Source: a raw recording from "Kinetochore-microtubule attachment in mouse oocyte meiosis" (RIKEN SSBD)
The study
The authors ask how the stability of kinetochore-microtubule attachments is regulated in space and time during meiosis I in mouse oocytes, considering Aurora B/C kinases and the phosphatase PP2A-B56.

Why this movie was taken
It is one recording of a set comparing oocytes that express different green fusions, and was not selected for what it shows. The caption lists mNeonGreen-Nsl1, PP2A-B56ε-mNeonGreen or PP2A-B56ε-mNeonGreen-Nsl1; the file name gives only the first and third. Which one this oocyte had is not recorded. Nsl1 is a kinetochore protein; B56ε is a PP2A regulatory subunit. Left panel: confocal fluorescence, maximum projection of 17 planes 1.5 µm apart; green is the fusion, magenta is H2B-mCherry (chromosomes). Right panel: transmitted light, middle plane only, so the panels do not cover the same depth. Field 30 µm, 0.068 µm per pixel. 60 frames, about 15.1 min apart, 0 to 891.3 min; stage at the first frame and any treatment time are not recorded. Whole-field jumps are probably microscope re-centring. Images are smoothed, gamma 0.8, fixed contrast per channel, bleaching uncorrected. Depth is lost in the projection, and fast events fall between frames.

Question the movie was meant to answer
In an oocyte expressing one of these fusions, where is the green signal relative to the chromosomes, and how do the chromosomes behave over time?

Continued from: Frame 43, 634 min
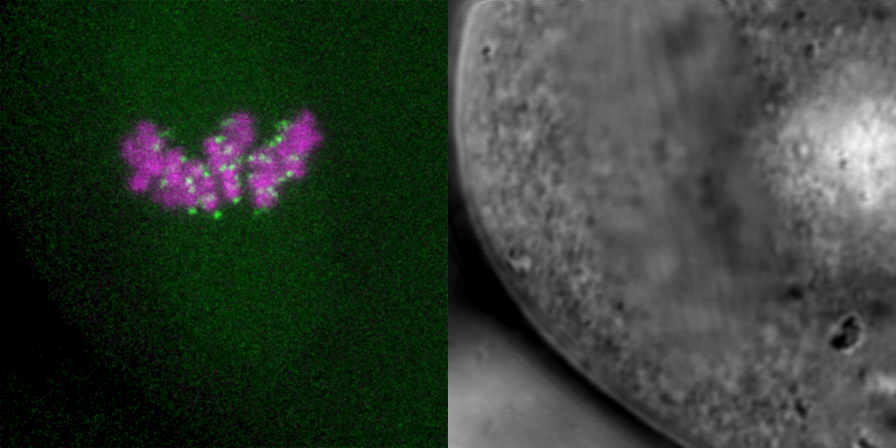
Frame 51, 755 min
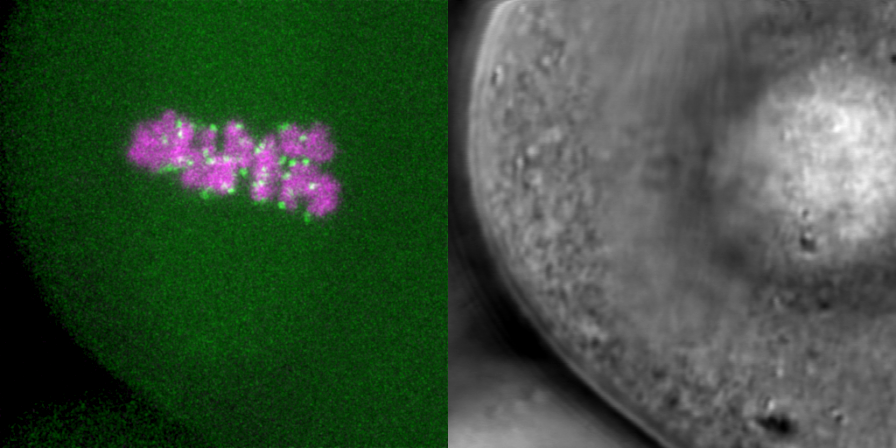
The oocyte is still arrested in metaphase II, about 3.8 hours after the plate was first clear. The crescent at 634 min did not persist: by 650 min the band was straighter. Gaps opened at 680 min and had largely closed by 695 min, so it was probably local chromosome sliding or a brief tilt, not loss of attachment. The plate has since stayed about 14 µm long and mostly 5 to 6 µm thick, rocking by 10 to 20° in either direction. It remains about 7 µm from the nearest cortex in view, suggesting that the spindle holds its position while chromosomes adjust.

Fusion foci remain on both faces and within the band, whereas the plate's outer ends are mostly H2B without foci. This fits telocentric mouse chromosomes, with kinetochores held inside the spindle and arms pushed outward. One end has been forked since 725 min, and its outer lobe carries a focus on its poleward side as well as others between the lobes. A single chromosome may therefore sit slightly off the plate there, but nothing like two separating sets exists, so this is not anaphase.

Diffuse fusion signal rose at 710 min and stayed up. The dark gap outside the oocyte brightened little, but the neighbouring body did, so accumulation and imaging changes both remain possible.

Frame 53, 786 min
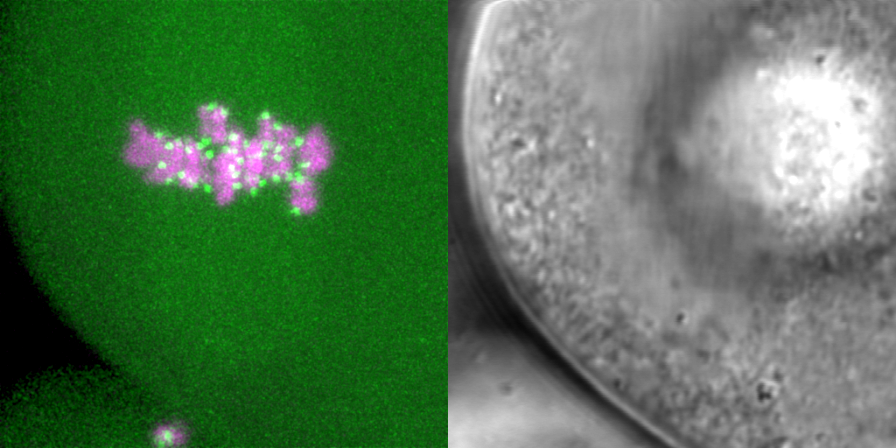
The oocyte is still in metaphase II, but a few chromosomes have moved off an otherwise maintained plate. At 770 min the band was uneven, with a lobe of H2B at the end that had been forked at 755 min. By 786 min its core is about 4 to 5 µm thick, while one chromosome projects toward each presumed pole, one of them from that same end, giving a total span near 7 µm. Both projections carry fusion foci at or near their outer tips, so kinetochores may be leading them poleward through temporarily unequal pulls. Tilted chromosomes could look similar. Most foci remain within the band or on both faces, so this is not anaphase II.

A rounded, out-of-focus body, probably the oil droplet left by injection, has drifted closer: its centre lies about 9 µm from the plate's, against 13 µm until 695 min, and it now overlaps one end in projection.

A small H2B body with fusion signal has appeared about 19 µm from the plate, beyond the oocyte's edge. It is probably polar-body chromatin returning to view, perhaps only part of it. Diffuse fusion signal rose abruptly, but transmitted light and H2B brightened with it, so most of that jump is an imaging change.

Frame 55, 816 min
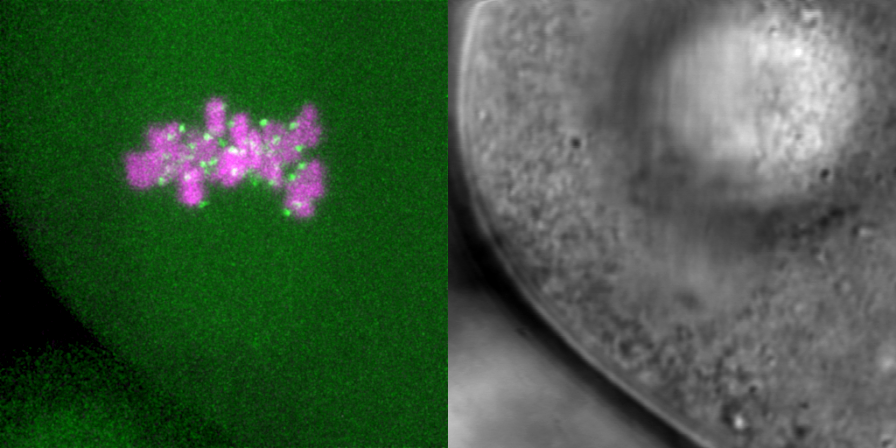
The oocyte remains in metaphase II, but its plate is holding alignment less tightly. Chromosomes projected from both faces through 801 min, and by 816 min a further one stood out toward one presumed pole while the nearby plate end forked. The whole group now spans about 8 µm along the spindle axis, against nearly 7 µm at 786 min, yet remains about 13 to 14 µm across. Brief imbalances between poleward pull and forces pushing arms outward could produce this, as could tilt.

Two projections toward one pole carry fusion foci at or near their tips. The opposite one had tip foci until 801 min but shows none clearly at 816 min, weakening the case for kinetochore-led movement there. Most foci remain within the band, so this is not anaphase II.

The oocyte's diffuse fusion signal fell back together with transmitted light, while the neighbouring body's did not clearly fall. The brightening at 786 min was therefore mainly an imaging change, and no turnover of the fusion can be read from its reversal.

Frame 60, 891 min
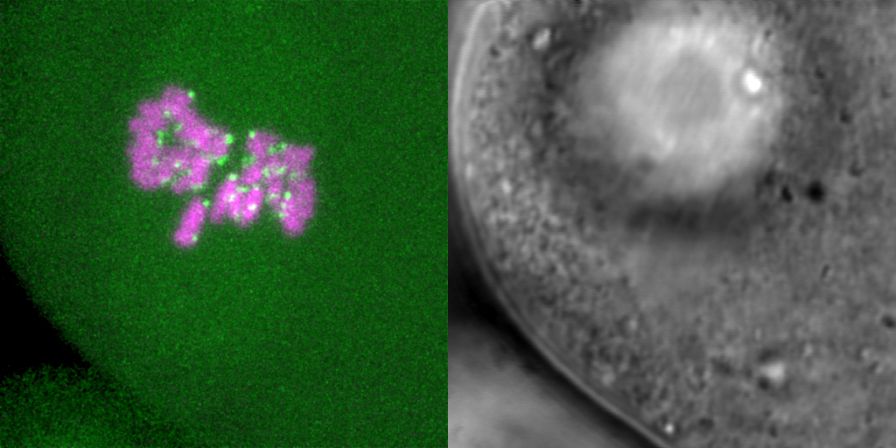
The oocyte is still in metaphase II at the end of the recording, but its plate has come apart into loosely aligned groups. One chromosome moved farther toward a presumed pole until it stood alone at 846 min, then by 861 min it lay beside neighbours that had shifted the same way. Gaps opened across the band from 846 min. By 891 min two clusters and one off-plate chromosome remain, covering nearly 11 µm along the original axis against about 8 µm before, partly because the assembly tilted by about 20°.

This is not anaphase II: the main gap runs roughly parallel to the fibrous streaks, so chromosomes parted side by side rather than toward opposite poles. Fusion foci lie within both clusters, and one cluster rings several foci with arms outward, perhaps through a local tilt. Kinetochores thus retain the fusion while alignment weakens.

The probable oil droplet kept approaching, its centre now about 6 µm from the plate's in projection, so crowding of the spindle is possible, though its depth is unknown. Spindle ageing, imaging stress or altered attachments could equally contribute; in other mouse eggs, losing inner-centromere Aurora B/C misaligns metaphase II chromosomes [PMC11442388]. Neither the fusion's identity nor its effect can be inferred without a control.

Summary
In this oocyte, fusion-marked kinetochores link chromosomes to an unlabelled spindle, while chiasmata and cohesin resist poleward pull. At 0 min it was in prophase I, with centromeric foci around the nucleolus and in probable chromocentres. The nuclear envelope broke down between 15 and 30 min, when the diffuse fusion entered the nucleus, and bivalents condensed by 76 min. They regrouped by 166 min and increasingly shared one axis from 181 min. By 257 min most had foci toward opposite ends, suggesting bipolar tension, yet they stayed scattered. Two loose tiers formed at 347–363 min, shortening the group from about 17 to 13–14 µm, but this was partly lost by 378 min and no plate was sampled before homologues separated by 393 min.

The retained chromosomes formed a dense mass at 423–453 min without visibly rebuilding a nucleus, then dispersed in prometaphase II by 483 min. The other set probably entered a polar body, although its extrusion was missed. A probable metaphase II plate formed by 529 min and held for hours with passing unevenness. Chromosomes projected from it by 786 min, and it loosened clearly from 831 min and split into clusters by 891 min, without anaphase II.

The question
The movie answers this partly. Localisation is clear: foci mark probable centromeres at 0 min, opposite bivalent ends at 257 min, and the poleward ends of separating chromosomes at 393 min. In metaphase II (589 min), they lie on both faces of the plate and within it, and they remain at 891 min. A diffuse cytoplasmic signal is also present: it sank almost to the display floor by about 290 min and recovered after the first division. Three other oocytes of the set show a similar fall and at least partial recovery, one of them without any anaphase, so the recovery does not report meiotic exit. Abrupt brightenings at 166, 589 and 786 min also affect H2B and transmitted light and are imaging changes. Chromosome behaviour is clear in outline: bivalents stretch without aligning, homologues separate, then chromosomes align and later lose order. Projection, sparse sampling and field jumps obscure individual attachments and polar-body formation. With the fusion unidentified and no control or microtubule label, the movie cannot show whether extra PP2A-B56 altered attachment stability.

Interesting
1. Homologues separated from staggered positions, though chromosomes later aligned in meiosis II. Mouse oocytes are known to complete meiosis I despite misaligned bivalents [PMC3898714], but here almost the whole set was staggered. Another oocyte of the set held a meiosis I plate for hours without dividing, so behaviour differs within this mixed group. I am confident that no plate was sampled, but unsure why. Faster imaging with microtubule and Mad2 markers, in oocytes expressing each known fusion, would test this.

2. At 393 min, two chromosomes lay end to end midway between the sets, with foci facing apart. They could be homologues that separated late or stayed linked; overlap makes this uncertain. Fast three-dimensional tracking, cohesin staining and chromosome counts in metaphase II could distinguish these and reveal missegregation.

3. As the metaphase II plate loosened, a rounded, out-of-focus body drifted toward it, from about 13 µm between centres until 695 min to about 6 µm at 891 min. It is probably an oil droplet left by injection, like the smooth body at 0 min. It might press on the spindle, but its depth is unknown, and the link is weak: another oocyte of the set had a loose metaphase II plate with no droplet in view, and one kept its chromosomes grouped in a meiosis I plate with a droplet beside the spindle. Ageing or imaging stress is equally plausible. Three-dimensional imaging and comparison with droplet-free and less-exposed oocytes would test this.

